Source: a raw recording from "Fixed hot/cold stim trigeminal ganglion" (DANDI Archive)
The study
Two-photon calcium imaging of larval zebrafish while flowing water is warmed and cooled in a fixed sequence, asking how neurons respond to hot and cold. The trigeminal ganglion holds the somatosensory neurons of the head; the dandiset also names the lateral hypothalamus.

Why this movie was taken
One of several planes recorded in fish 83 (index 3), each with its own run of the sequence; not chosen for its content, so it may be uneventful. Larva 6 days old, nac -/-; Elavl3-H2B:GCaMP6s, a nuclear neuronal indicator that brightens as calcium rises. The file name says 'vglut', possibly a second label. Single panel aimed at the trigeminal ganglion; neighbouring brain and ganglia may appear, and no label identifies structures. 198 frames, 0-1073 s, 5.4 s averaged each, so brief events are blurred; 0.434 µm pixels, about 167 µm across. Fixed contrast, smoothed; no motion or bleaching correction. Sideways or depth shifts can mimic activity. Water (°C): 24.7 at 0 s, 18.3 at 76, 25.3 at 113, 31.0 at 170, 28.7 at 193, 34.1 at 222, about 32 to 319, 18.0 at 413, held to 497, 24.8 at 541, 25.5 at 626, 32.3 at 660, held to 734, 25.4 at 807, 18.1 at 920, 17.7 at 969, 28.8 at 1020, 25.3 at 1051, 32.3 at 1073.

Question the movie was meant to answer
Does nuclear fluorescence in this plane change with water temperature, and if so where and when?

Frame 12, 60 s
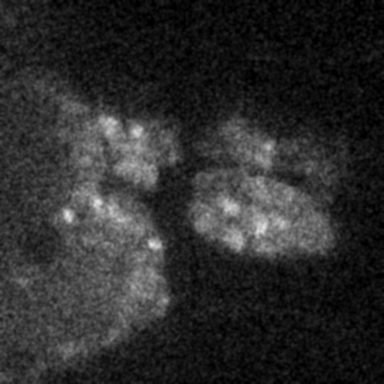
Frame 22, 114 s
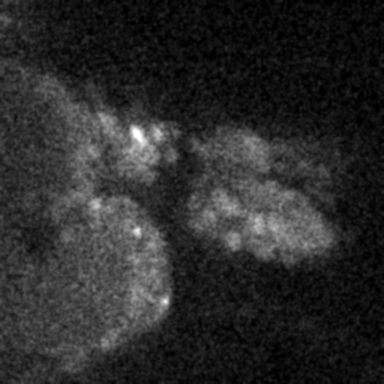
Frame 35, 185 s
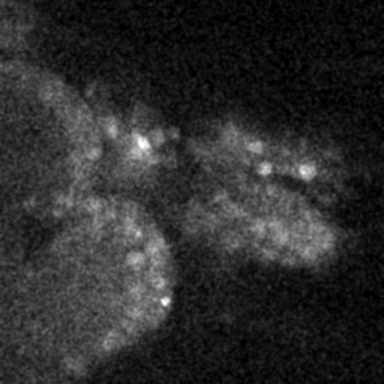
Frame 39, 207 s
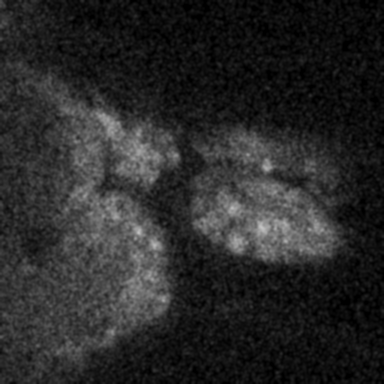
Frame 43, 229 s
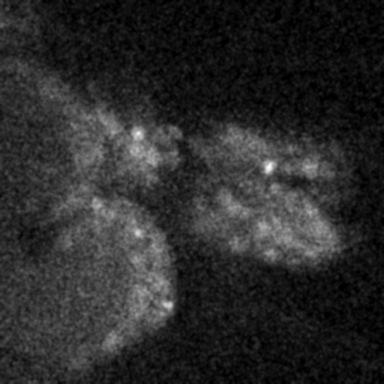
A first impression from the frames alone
One neuron spot turns on near 18-20 °C in three cold periods and turns off early in rewarming. Seen: the same spot is bright around 60-87 s, 398-517 s and 921-986 s. It fades by 98, 534 and 1002 s while main-ganglion nuclei stay recognisable. All three onsets fall near 18-20 °C, although the coolings differ in rate and starting temperature. That suggests an absolute cold threshold with little adaptation, not a response to falling temperature. Established: zebrafish lack trpm8, so the transducer is unknown. Inference: this is a tonic cold sensor. Caveat: the spot is also bright at 108-136 s and 229 s, so it may hold two cells.

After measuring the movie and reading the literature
One larval fish neuron stays on in cold
In a larval zebrafish, one small nucleus beside a head ganglion lit up each of the three times the water was cooled to about 18 °C, stayed lit while it stayed cold and went dark on rewarming, but it also lit a few times in warm water.

Two claims in the finding cannot be tested here. An absolute threshold needs clearly different cooling speeds, and the three ramps differ only from 0.11 to 0.16 °C/s at onset. Little adaptation needs an unclipped signal, and the spot is clipped; what can be measured declines somewhat in the holds. A second plane, tested as a replicate, partly opposes the threshold claim.

What is seen is solid. In a small cluster of nuclei beside the main ganglion, one spot lights up in all 3 cold periods. It is bright in 28 of 29 frames below 18.5 °C and in 6 of 130 above 24 °C, and it ranks first in the plane for repeatable cold activation. It stays lit through both cold holds while a nearby brain cell fires and fades. Focus changes do not explain the first and third responses, during which the surroundings stay matched at 0.92-0.97; in the second the match is weaker, 0.87-0.89.

Falling temperature alone is not the trigger. Cooling from 30 to 25 °C at about 0.11 °C/s leaves it silent; the same speed from 24 to 18 °C goes with activation. This supports a neuron excited by sustained cold.

Against a fixed threshold: onset runs from 18.2 to 22.4 °C depending on period and measure. In plane 2 the spot at the same position, probably the same cell, is bright in 29 of 30 frames below 18.5 °C but is weak in the first cold period and also bright at 855-882 s, at 24-22 °C. The original spot is moderately bright at 10-38 s and bright at 108-147 s, 157-174 s and 223-229 s, in warm water. At 108-147 s the peak lies about 2.5 px off and the plane has moved, so a second cell is likelier, but this is inferred. Between 19 and 24 °C it is bright in 5 of 23 falling and 10 of 11 rising frames, as a slow nuclear indicator would give.

Averaging to 5.4 s blurs onset by up to 0.9 °C and smoothing mixes neighbours; neither creates the response.

Replication is one plane of the same fish out of five movies, with reservations. No source paper was found. The nearest opened study concerns zebrafish gluk2, cited as a cold sensor active at or below 18 °C; threshold-sorted trigeminal cold receptors are established in mammals. Identity as trigeminal, transducer and the absence of trpm8 were not checked.

Verdict: one real cold-sustained neuron; a fixed, non-adapting threshold is untested and looks less likely than not.

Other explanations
1. Relative or adapting cooling threshold (amount cooled, or recent history): about 35%, not excluded; favoured by the plane 2 activity and the variable onset. Neighbour at (148,121) behaves so, responding from about 30 °C when cooled from 32 °C but near 20-21 °C when cooled from 24 °C.
2. Pure cooling-rate response: about 7%. Against: silent at 767-807 s, lit in the holds.
3. Focus or tissue shift: about 5% for the first and third responses; about 10% for the second alone, where similarity is 0.87-0.89. Likely contributes to 108-147 s.
4. Two or more cells overlapping at this position: about 55% for the warm episodes, compatible with the main reading. Separate cells at (143,141) and (160,133) light as fast warming ends and are clear in planes 2 and 3. Not proven: if instead it is one cell, it is not purely cold-tuned.
5. Direct temperature effect on fluorescence: about 2%; neighbours do not switch together.
Could processing produce it? Averaging 13 frames blurs onset by up to 5.4 s, about 0.6-0.9 °C, and smoothing mixes neighbours within a few pixels; fixed contrast clips the centre. These affect onset and plateau shape, not the presence of a tens-of-SD, three-times-repeated switch at one place.

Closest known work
Nearest opened: PMC9408333 (passages). Same: zebrafish larvae, cold near 18 °C; cites zebrafish GluK2 as a cold sensor with threshold ≤18 °C. Differs: knockout behaviour and transcriptomics, no neuronal recording. It provides a candidate transducer, so "unknown" is too strong, but nothing links it to this cell.
PMC11273221 (passages): review; trigeminal and dorsal root cold receptors imaged and sorted by temperature threshold. Same: kind of cell. Differs: mammals.
PMC7468449 (passages): review; mammalian low- and high-threshold cold fibres. Same kind; differs in animal and temperatures.
PMC4521366, PMC7352406 (not opened).
Left as new: only a single-cell example in a larval zebrafish head ganglion region.

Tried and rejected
Peak brightness for adaptation: clipped. The outer flank was meant as an unclipped substitute but is 80% clipped in this plane and 41% in plane 2, so it too is weak. First fit failed on bounds. Focus shift as the whole cause: rejected for the first and third cold periods, less firmly for the second. Pure rate response: rejected by 767-807 s. One cell for all bright episodes: unresolved; local registration at 114-136 s gives no horizontal shift, yet the peak moves about 2 px in x. Fish 60 as a replicate: not counted, onset varies by 6 °C.

